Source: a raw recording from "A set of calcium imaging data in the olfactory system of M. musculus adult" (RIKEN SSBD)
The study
In vivo two-photon GCaMP imaging (Olympus FV1000) of the adult mouse olfactory system, from sensory neurons to mitral/tufted cells, comparing activity during nasal airflow and during odors at several dilutions.

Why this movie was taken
It is one trial of a concentration series that also has blank, acetophenone-mixture and guaiacol-mixture trials. A living, tracheotomized mouse expresses GCaMP3 (calcium sensor) in olfactory bulb mitral/tufted cells; that these are dendrites in glomeruli is inferred. Odor: mixture containing acetophenone, 1:2700, read from the file label; proportions unknown. Artificial sniffing, one cycle per 0.6 s (inferred). Odor onset at about 55 s is inferred from signal timing in sampled trials, not recorded; offset is not given. Both panels show the same 509 x 24 µm strip, 0.66 µm per pixel, enlarged 3x. Top: fluorescence, lightly smoothed. Bottom: dF/F against the 48-53 s mean, 4 µm blur, detector offset not subtracted: black no change, red +30%, yellow +80%, white +150% or more, blue -25%, cyan -50%. 207 frames, 0.106 s apart, each the mean of 3 scans, cover 48.0-69.8 s of a 73 s recording. No motion or bleaching correction.

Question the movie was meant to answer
Does mitral/tufted calcium signal change during this dilute odor trial under artificial sniffing, and if so where, when and in which direction?

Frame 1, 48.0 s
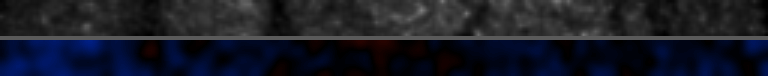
Mitral and tufted cells, the output neurons of the olfactory bulb, each send an apical dendrite into a glomerulus, where the axons of sensory neurons expressing one odorant receptor converge. Glutamate from those axons depolarizes the tufts, calcium enters, and GCaMP3 brightens; periglomerular and short-axon cells inhibit the tufts and the axon terminals, so calcium can also fall. The strip probably crosses several glomeruli: patches of mottled fluorescence, likely interwoven dendrites, are separated by darker gaps that could be glomerular borders or blood vessels. Because the mouse breathes through a tracheotomy, air is drawn through the nose independently of breathing. In other work, airflow alone can drive sensory neurons, partly through their mechanosensitivity, so the tufts may already be rhythmically active. The trial asks whether dilute odor adds to, suppresses or retimes that activity.

The network is now at its pre-odor baseline. Calcium sits slightly below the 48–53 s mean over much of the strip, most evenly in the patch at one end, while a few central spots are near or just above it. This probably reflects a low point between airflow-driven inputs, but one frame cannot separate that from noise or slight tissue movement, and a dip below an averaged baseline is not evidence of inhibition.

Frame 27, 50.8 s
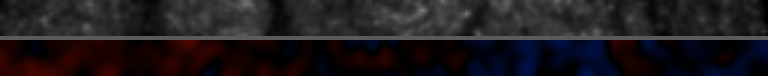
Before the odor, mitral/tufted calcium is already rising and falling together across whole glomerular-sized patches. The two neighboring patches at the end that began low are above their mean at 49.0 and 49.4 s, below it at 49.8 and 50.3 s, and above it again by 50.8 s. These swings, within about 10% of the mean across a patch, fit the 0.6 s airflow cycle, probably because each sniff excites sensory axons and then lets tuft calcium decay. Their breadth and return strengthen the earlier reading of the first frame as a trough.

The opposite end is near its mean at 49.0 s and rises by 49.4 s, then is still mixed or low at 50.8 s when the first end is high. Glomeruli may therefore follow the sniff at different phases, as known from other work, but this sampling is too sparse to measure a lag. The central dendrites change least. The dendrites keep their positions, making sideways movement an unlikely cause; small depth shifts remain possible.

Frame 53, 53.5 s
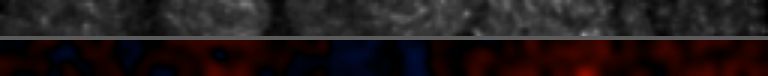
Before the presumed odor onset, mitral/tufted tufts keep cycling with airflow, and different glomeruli peak at slightly different phases. The large glomerular-sized patch nearer the opposite end is low at 50.8 s, brightens across its width at 51.2 s, is low again at 52.1 and 52.6 s, and is high at 53.1 and 53.5 s. The two patches at the first end are high at both 50.8 and 52.6 s, while it is low. At 52.1 s almost the whole strip is low.

Over all the cycles so far, the opposite-end patch and the far end beyond it rise and fall about 0.05–0.1 s before the two first-end patches, which run together. Sensory axons of different receptor types may differ in airflow sensitivity, or local inhibition may delay some tufts. Central dendrites swing about a quarter as much as the rest and are near their mean at 53.5 s. No sustained rise or suppression has appeared; this is the rhythm any odor effect must change.

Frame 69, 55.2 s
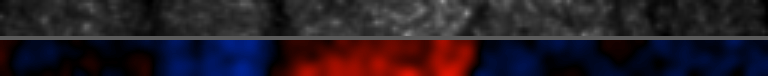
Odor-evoked excitation has probably begun, in the central glomerular territory. Until 54.7 s, all the tufts keep up their weak airflow-linked swings. At 54.9 s calcium rises slightly along nearly the whole strip, as after an ordinary sniff. By 55.2 s the center has climbed to about 15% above its mean, several times its own airflow swing, while the patches on both sides have fallen. The rise covers roughly 100 µm and stops at the dark borders, as expected if sensory axons of one receptor type, or of two adjoining glomeruli, release glutamate onto shared tufts. Unmoved dendrites and falling neighbors make a focus shift unlikely.

These central dendrites had followed airflow least, so weak airflow drive does not predict weak odor drive. The adjacent first-end patch is about 9% low, barely deeper than its trough one sniff earlier, so lateral inhibition is possible but its usual trough would explain this. One sampled peak cannot yet show whether the response lasts, and because onset is inferred from the signal, latency is unknown.

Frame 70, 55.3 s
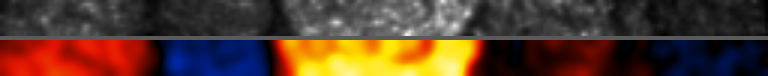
The odor response is now steep, and it recruits a second glomerulus. In about 0.1 s, the central tufts go from about 15% above their mean to about 80%, and to over 100% in places. This far exceeds the airflow swings, so sensory axons are probably firing together and driving strong calcium entry through tuft glutamate receptors and voltage-gated channels. GCaMP3 responds slowly, so the underlying depolarization probably began earlier and rose faster.

The outer first-end patch, near its mean at 55.2 s, is now about 25–30% up across its width, so the response is not confined to the center. Its later rise may reflect weaker receptor affinity, slower axonal recruitment or its own sniff phase.

The patch between these two sits about 11% below its mean, just past its pre-odor troughs. It had cycled with the outer patch before odor, so their split shows that odor input separates neighboring glomeruli. Interglomerular inhibition becomes more plausible, but a prolonged trough without odor drive remains possible. The opposite-end patch recovers to slightly above its mean, within its airflow range.

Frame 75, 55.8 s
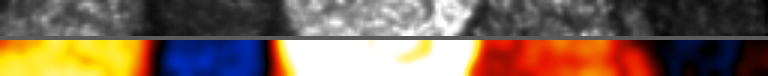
The odor response now builds sniff by sniff. The central tufts level off at about 115–120% above their mean from 55.4 to 55.6 s, then step up again at 55.7 s and exceed 150% almost throughout by 55.8 s. The outer first-end patch sags and rises with them to about 85%. The second step follows the first by about 0.5 s, near one airflow cycle, so a second odor-laden sniff has probably driven the sensory axons before calcium and GCaMP3 could relax.

The opposite-end patch joins on the same two sniffs, weakly at 55.4 s, when it reaches about 15%, just beyond its airflow range, and strongly at 55.8 s, at about 35%. It now trails the center by about one frame, so odor drive may have reversed the lead seen before odor; weaker or slower receptor activation could explain this.

The patch between the two first responders stays 10–14% low for a full cycle, so an ordinary trough no longer suffices. The far-end tufts also skip the pulse due near 55.4 s and stay about 5% low until 55.8 s. Interglomerular inhibition is likelier for both, as released by short-axon cells in other work (PMC7304284), although odor blocking their airflow-driven sensory input would look similar.

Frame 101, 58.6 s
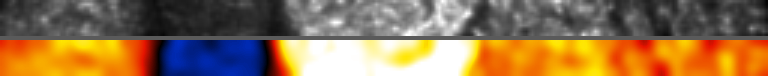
The odor response spreads to one more glomerulus and then settles into a sniff-modulated plateau. Tufts at the far opposite end, just below their mean at 55.8 s, are about 15% up by 56.0 s, 40–45% up by 56.8 s, and then swing between about 35 and 55% through 58.6 s. They start about 0.8 s after the center, a little over one sniff, perhaps because their sensory axons carry a less sensitive receptor and need repeated inhalations, or because early inhibition held them back. Polysynaptic excitation is also possible.

Odor also retimes these tufts: before it they peaked slightly ahead of the outer first-end patch, and now they peak about 0.2 s after it. At 58.4 s the outer patch is near 95% and the far end near 40%; at 58.6 s they are at 60% and 55%. The patch between the far end and the center cycles between about 45 and 85%. The center's peaks already ease, from an estimated 190% to 180%, so its drive is not growing.

The suppressed patch holds about 12–16% below its mean through more than four cycles, with its rhythm cut to about a third. Persistent inhibition or lost airflow input would both fit; the unsubtracted offset means its true fractional drop is larger.

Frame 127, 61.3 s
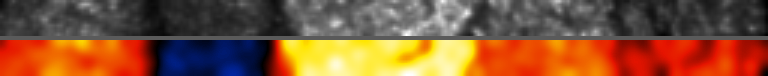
The odor response ends its plateau abruptly: the sniff due at 61.3 s fails to rebuild calcium in the early responders. Their peaks had eased only slightly, the outer first-end tufts from about 90% above their mean at 59.5 s to 85% at 60.7 s and the center from an estimated 170% to 165%. At 61.3 s, the same phase as 59.5 s and 60.7 s, the outer tufts reach only about 45–50%, the opposite-end patch 45% instead of 70–80%, and the center about 100%.

Such a sudden shared loss after about six seconds of steady response suggests that the odor has just ended. Receptor adaptation or feedback inhibition of sensory terminals better explains the slow easing before it. The far-end tufts, which peak about 0.2 s after the outer patch, are still cycling between roughly 25 and 45%, with about 30% now.

The suppressed patch is still below its mean but eases from about −14% to −9% in this last step. That would fit inhibition weakening as its neighbors quieten, but it has made similar brief excursions on the plateau.

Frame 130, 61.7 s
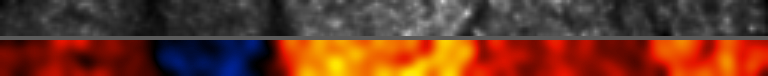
The excited tufts are losing calcium quickly, while those at the far end still take up a fresh input. In about 0.3 s the center falls from roughly 100% to 57% above its mean, the outer first-end patch from 45% to 15%, and the opposite-end patch from 45% to 20–25%. The outer patch is now well below the troughs on the plateau, so this exceeds the usual between-sniff dip. Such smooth falls probably reflect weakened glutamate input, with calcium clearance and slow GCaMP3 relaxation setting the pace.

The far-end tufts instead rise from about 30% to 40% over the first 0.2 s and hold, within a sharp border. Their opposite direction argues against bleaching or a focus shift and preserves their separate sniff phase. Odor offset is likely for the others but remains unproven, since no stimulus time was recorded.

The suppressed patch comes within about 3% of its mean at 61.4 s, higher than at any time on the plateau, and slips back only to about −7%. Its release has probably begun, although its neighbors are still well above baseline.

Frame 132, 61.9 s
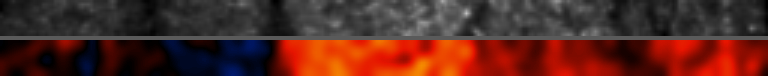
Odor drive to the excited glomeruli has probably weakened sharply, because nearly a full sniff cycle has now passed without rebuilding their calcium. Compared with 61.3 s, at nearly the same phase of the inferred 0.6 s cycle, the central tufts have fallen from roughly 100% to 40% above their mean, and the opposite-end patch from 45% to about 18%. The outer first-end tufts are back near their mean, within their pre-odor airflow range. This strengthens odor offset as an explanation, though adaptation remains possible. The center more than halves in about 0.6 s, so clearance and slow GCaMP3 relaxation could account for much of its remaining signal.

The far-end tufts now decline too, from about 40% to 23%, but are hardly lower than at the same phase one cycle earlier. Their late input may therefore outlast their neighbors'.

The suppressed patch is near −10% at 61.75 s, then eases to about −4%. Release from inhibition or returning airflow drive could explain this, but one frame cannot establish recovery.

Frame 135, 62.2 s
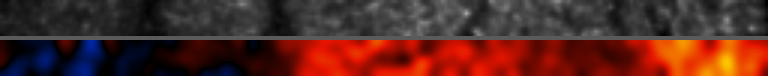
The far-end tufts receive another strong input while the early responders keep relaxing, so the odor response is ending glomerulus by glomerulus. Calcium there climbs over about 0.3 s from roughly 23% to 47% above its mean, sharply bounded by the neighboring territory. This comes about one airflow cycle after their previous rise and exceeds it, supporting a sniff-locked input that outlasts the others. Their sensory axons may still sense lingering odor, or inhibition may be lifting; a purely airflow-driven rebound is also possible, though this swing is larger than any before odor.

The central tufts sink only from about 40% to 25%, a slower fall that fits a calcium and GCaMP3 tail with little new drive. The opposite-end patch bumps up briefly, within its airflow range.

The suppressed patch slightly exceeds its mean, by 3–5%, and stays there for three frames, its clearest recovery so far. The outer first-end tufts meanwhile dip about 4% below theirs, so the recovery is local. Weaker inhibition or returning airflow input could explain it.

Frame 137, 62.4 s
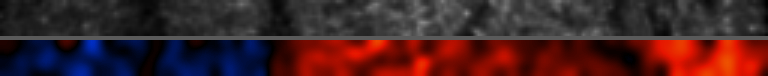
Nearly all the territories lose calcium together over about 0.2 s, probably because the network is between sniffs and odor-driven input is waning. The far-end tufts fall from roughly 47% to 30% above their mean, turning down about one airflow cycle after their previous decline began. This supports brief, sniff-locked input rather than a renewed plateau. The central tufts ease to about 20%, and the opposite-end patch to about 12%, continuing their slow relaxation. The dark border beside the far end returns to its mean, but sparse signal there makes that hard to interpret.

The formerly suppressed patch drops from just above its mean to about −6%, matching the outer first-end tufts. Its rise at 62.2 s was therefore a transient peak, not the lasting recovery it may have seemed. A swing this size lies within the pre-odor airflow range, so airflow-linked cycling may be returning as inhibition lifts. Persisting weak inhibition would look similar, and one swing cannot decide.

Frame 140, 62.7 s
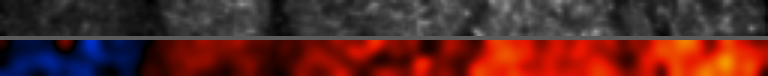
A new sniff-locked input now reaches three glomeruli, including the formerly suppressed one, showing that sensory drive has not simply faded everywhere. The suppressed tufts climb from about −6% to 14% above their mean, about one airflow cycle after their previous peak and higher than it. This is their clearest sign of release so far: inhibition has probably lifted enough for airflow to drive them again, perhaps with some rebound, although lingering odor could contribute.

The opposite-end tufts rise from about 12% to 30%, interrupting the slow relaxation noted earlier. The far-end tufts dip at 62.5 s, then regain about 40%, turning upward about one frame after those two, so their later sniff phase persists.

The outer first-end tufts stay about 7% low with no pulse, reversing their split from the suppressed neighbor during odor. Adapted sensory neurons, as after longer odor exposure in other work (PMC4585128), or lasting inhibition could silence them. The central tufts, near 16%, show no clear rebound either, but they barely followed airflow before odor, so their smooth decline is no sign of lost input.

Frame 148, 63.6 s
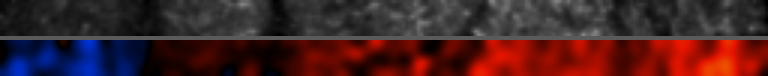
Airflow-linked cycling is now re-established in the formerly suppressed glomerulus, making its release more than a single rebound. Its tufts fall from about 14% above their mean to near it by 62.9–63.0 s, climb to 20% by 63.2 s, then sink to about 5% by 63.6 s. The peaks are roughly one sniff apart, and both they and the troughs lie above those around 62.2–62.4 s. Sensory input probably meets less inhibition, or the tufts are briefly more excitable after it; lingering odor could also contribute.

The opposite-end tufts cycle in step, between about 18% and 31%. The far-end tufts reach their trough one to two frames later and rebound only to about 37%, less than before, so their late input seems to be waning.

The outer first-end tufts stay 7–9% low with hardly any rhythm, although they followed airflow before odor. Their silence over more than a sniff favors adapted sensory neurons, lasting inhibition or after-hyperpolarization over a prolonged trough. The center drifts to about 10%, without a clear rebound.

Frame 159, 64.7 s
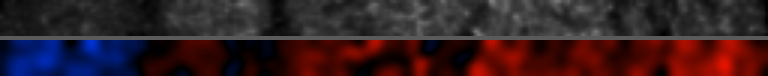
The glomerular network is moving from odor-driven activity back to airflow-linked cycling, at different rates along the strip. The formerly suppressed tufts cycle for two more sniffs, from about 4% above their mean to 17–18% at 63.9 and 64.4 s, with troughs at 64.1 and 64.7 s. Their steady swing, now slightly larger than before odor, suggests that airflow input has returned rather than a fading rebound.

The opposite-end tufts reach about 37% at 63.9 s but only about 23% on the next sniff. The far-end tufts, still turning upward later, fall from a peak near 33% to one near 23%. Their residual drive is therefore weakening, probably as odor clears or after-excitation decays. The center sinks to about 7%, with no clear rhythm.

The outer first-end tufts remain 7–10% low, at or just below their deepest pre-odor troughs. Because their baseline included airflow-driven calcium, lost input from adapted sensory neurons could explain most of this; active inhibition or after-hyperpolarization may add the rest.

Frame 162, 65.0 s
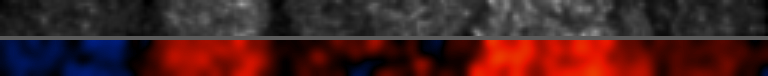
A fresh airflow-linked input reaches the formerly suppressed and opposite-end glomeruli, while the far-end tufts are still relaxing from their previous one. Between 64.8 and 65.0 s, the formerly suppressed tufts rise from about 6% to 21% above their mean, and the opposite-end tufts from about 10% to 29%. Both fill to their dark borders, as expected if sensory axons release glutamate across a whole glomerulus. The rise falls about one sniff after the last, at the expected phase. The opposite-end rebound is larger than on the previous sniff, so sniff-to-sniff strength varies, perhaps with changing inhibition or lingering odor.

The far-end tufts fall from about 18% to 7–9%, their lowest since joining the response, so their late drive does seem to be fading. Their opposite direction again fits a later sniff phase and argues against a focus shift.

The center stays near 5% without a clear pulse. The outer first-end tufts ease from about −10% to −6% with this sniff, the first hint that airflow is reaching them again, but one small rise is not recovery.

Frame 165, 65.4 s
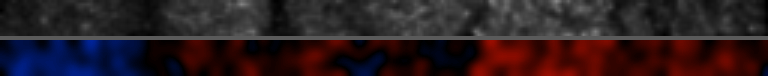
The glomeruli relax after the sniff at different moments, with the far-end tufts again taking up input as their neighbors lose calcium. The formerly suppressed tufts fall from about 21% above their mean to 7% by 65.2 s, then level off close to it. The opposite-end tufts decline more gradually, from about 29% to 12% by 65.4 s. They may still receive some sensory input, or clear a larger calcium load more slowly; inhibition could also cut the first patch's input short.

The far-end tufts rise from about 8% to 15% at 65.1–65.2 s, then ease. Their low point at 65.0 s was therefore a trough, not the end of their drive. The pulse is smaller than their last and no larger than their swings before odor, so airflow alone could now explain it.

The center stays near 3–5% without a clear pulse. The outer first-end tufts crest at about −5% at 65.1 s, one frame after the formerly suppressed patch, then sink to about −8%. A sniff-timed rise and fall of this kind suggests that a weak airflow response is returning, at well under its pre-odor size.

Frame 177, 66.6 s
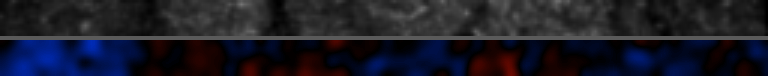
The glomerular network has largely returned to airflow-linked cycling, with little odor-driven calcium left between sniffs. The formerly suppressed tufts peak at about 15% above their mean at 65.6 and again at 66.2 s, one airflow cycle apart, and sink to it at 65.9 and 66.5 s. The opposite-end tufts peak in step at 12–14%, but their troughs now reach their mean for the first time since the odor response, so their residual excitation has probably cleared.

The far-end tufts are low at 65.6 s, rise to about 11% at 65.8 s as the others fall, and end just below their mean. Their later sniff phase outlasts their odor drive.

The outer first-end tufts remain low but now pulse with each sniff, cresting near −5% at 65.7 and 66.2 s and sinking to about −9% between. Their rhythm is a little under half its pre-odor size, so their loss of airflow response was temporary and partial recovery has begun, probably as sensory neurons recover from adaptation or inhibition wanes. The central tufts slip about 2% below their mean without a pulse; slight bleaching could explain that.

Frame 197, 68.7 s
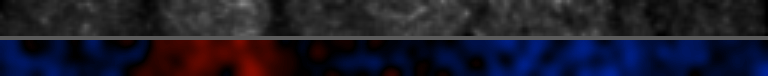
Airflow-linked cycling persists most strongly in the formerly suppressed glomerulus, while the odor-excited ones settle below baseline with weaker rhythm. Its tufts peak about 16% above their mean at 66.9, 67.4 and 68.0 s, sink almost to it at 67.2, 67.7 and 68.3 s, and rise again by 68.6 s, matching one input per sniff.

The outer first-end tufts follow the same sniffs, slightly later and from below baseline, cresting near −5% at 66.9, 67.5, 68.1 and 68.6 s and sinking to about −8% between. Their airflow input has therefore returned at about half strength, while their mean stays low.

The opposite-end tufts lose ground instead: their peaks slide from about 11% at 66.9 s to 5% at 67.4 s, −3% at 68.0 s and −5% at 68.5 s, with shrinking swings. Part of their earlier excitation may have been residual odor drive. The far-end tufts drop to about −5% with little rhythm, and the center is about 3% low.

Because the glomerulus odor did not excite keeps the fullest rhythm, sensory adaptation or lasting inhibition after excitation is plausible. Bleaching may contribute, but uniform bleaching would not spare it.

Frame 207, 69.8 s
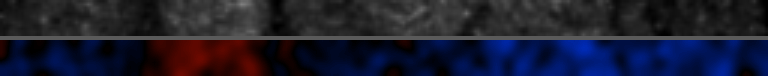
The formerly suppressed glomerulus ends the movie following each sniff at its full pre-odor strength, and the outer first-end one follows at about half strength. The first patch's tufts fall to their mean by 69.0 s, return to about 11% above it at 69.3 s, sink again by 69.6 s and reach about 9% at 69.8 s, so sensory axons probably still deliver one glutamate pulse per airflow cycle.

The outer first-end tufts crest near −4% on those same sniffs and sink to −8% between, extending a rhythm that has now run for several seconds. The opposite-end tufts stay 9–13% low and the far end 7–9% low, with only faint pulses; adapted sensory neurons or lasting inhibition remain plausible, with some bleaching.

Over the trial, dilute odor probably excited four territories at different times and suppressed one, which afterward kept the strongest airflow response. In this series' blank trial the same patches show no such excitation or suppression and the four that follow airflow keep their rhythm to the end, so neither airflow nor drift alone explains the changes.

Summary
Sensory axons sharing one receptor converge on a glomerulus and excite mitral/tufted dendrites; local interneurons can inhibit both. GCaMP3 reports the resulting calcium, slowly. From 48.0 to 54.9 s, tufts cycled within about 10% of baseline, probably driven by each artificial sniff; the center barely took part. At 55.2 s the central territory rose, followed at 55.3 s by the outer first-end patch, weakly at 55.4 s and strongly at 55.8 s by the opposite-end patch, and at 56.0 s by the far end, which had first skipped a pulse. The center passed 150% above baseline by 55.8 s, after a second step about one sniff later, and peaked near an estimated 190%. The patch between the first two responders stayed about 10–16% low until 61.3 s. Peaks eased slowly until 60.8 s; then the early responders failed to rebuild at 61.3 s and fell, while the far end still pulsed to about 47% at 62.2 s. The suppressed glomerulus rose above its mean at 62.7 s and cycled each sniff until 69.8 s. The outer first-end tufts, nearly silent and 6–10% low, regained about half their rhythm from 65 s; the opposite and far ends settled 7–13% low with faint pulses, the center about 3% low.

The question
Yes, with limits. Mitral/tufted calcium clearly changes, in both directions and by glomerulus. Four territories rise from 55.2 s, strongest in the center; one falls and stays low for about ten sniffs. In the blank trial of the same strip, means at 57–61 s stay within −2 to +7% of baseline (here about +140, +73, +64, +41 and −13%) and airflow rhythm persists, so airflow, drift or bleaching alone is not the cause. Sharp borders, opposite directions and dendrites steady to within about 1 µm argue against movement. The 1:900 trial repeats the pattern, and the shared fall near 61.2 s in the 1:900 and guaiacol 1:2700 trials suggests the odor stops then. Exact onset and offset remain unrecorded, and one blank is not a set of repeats. The guaiacol 1:2700 trial looks nearly the same, so this pattern need not be specific to acetophenone. Unsubtracted offset makes the percentages underestimates.

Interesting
1. After odor, excited glomeruli lose airflow rhythm to different degrees: the outer first-end patch falls nearly silent and recovers by half from 65 s, while the suppressed one keeps its full rhythm. The blank shows no such loss. Adapted sensory neurons, which explain habituation after longer exposure in other work (PMC4585128), or lasting inhibition could cause it. The contrast is sure, the cause is not. Image presynaptic calcium in sensory axons before and after odor.

2. The suppressed glomerulus lies between the two earliest responders. Short-axon cells can inhibit neighboring glomeruli (PMC7304284), but odor could also reduce its airflow-driven input. The same patch is suppressed at 1:900 and by guaiacol 1:2700, yet excited by guaiacol 1:100, so it can respond to odor and its net sign depends on the stimulus. The drop is sure; inhibition is moderately likely. Measure glutamate release there, then block GABA receptors or silence short-axon cells during odor.

3. Odor retimes the far-end tufts. They peak slightly before the outer first-end patch before odor, about 0.2 s after it during odor, and stay late afterward; in the blank they stay early. They also miss a pulse before joining about 0.8 s after the center. Early inhibition, a less sensitive receptor or a slowly clearing component could cause this. The timing is fairly sure, the mechanism a guess. Vary concentration, give mixture components singly, and record odor delivery with a photoionization detector.

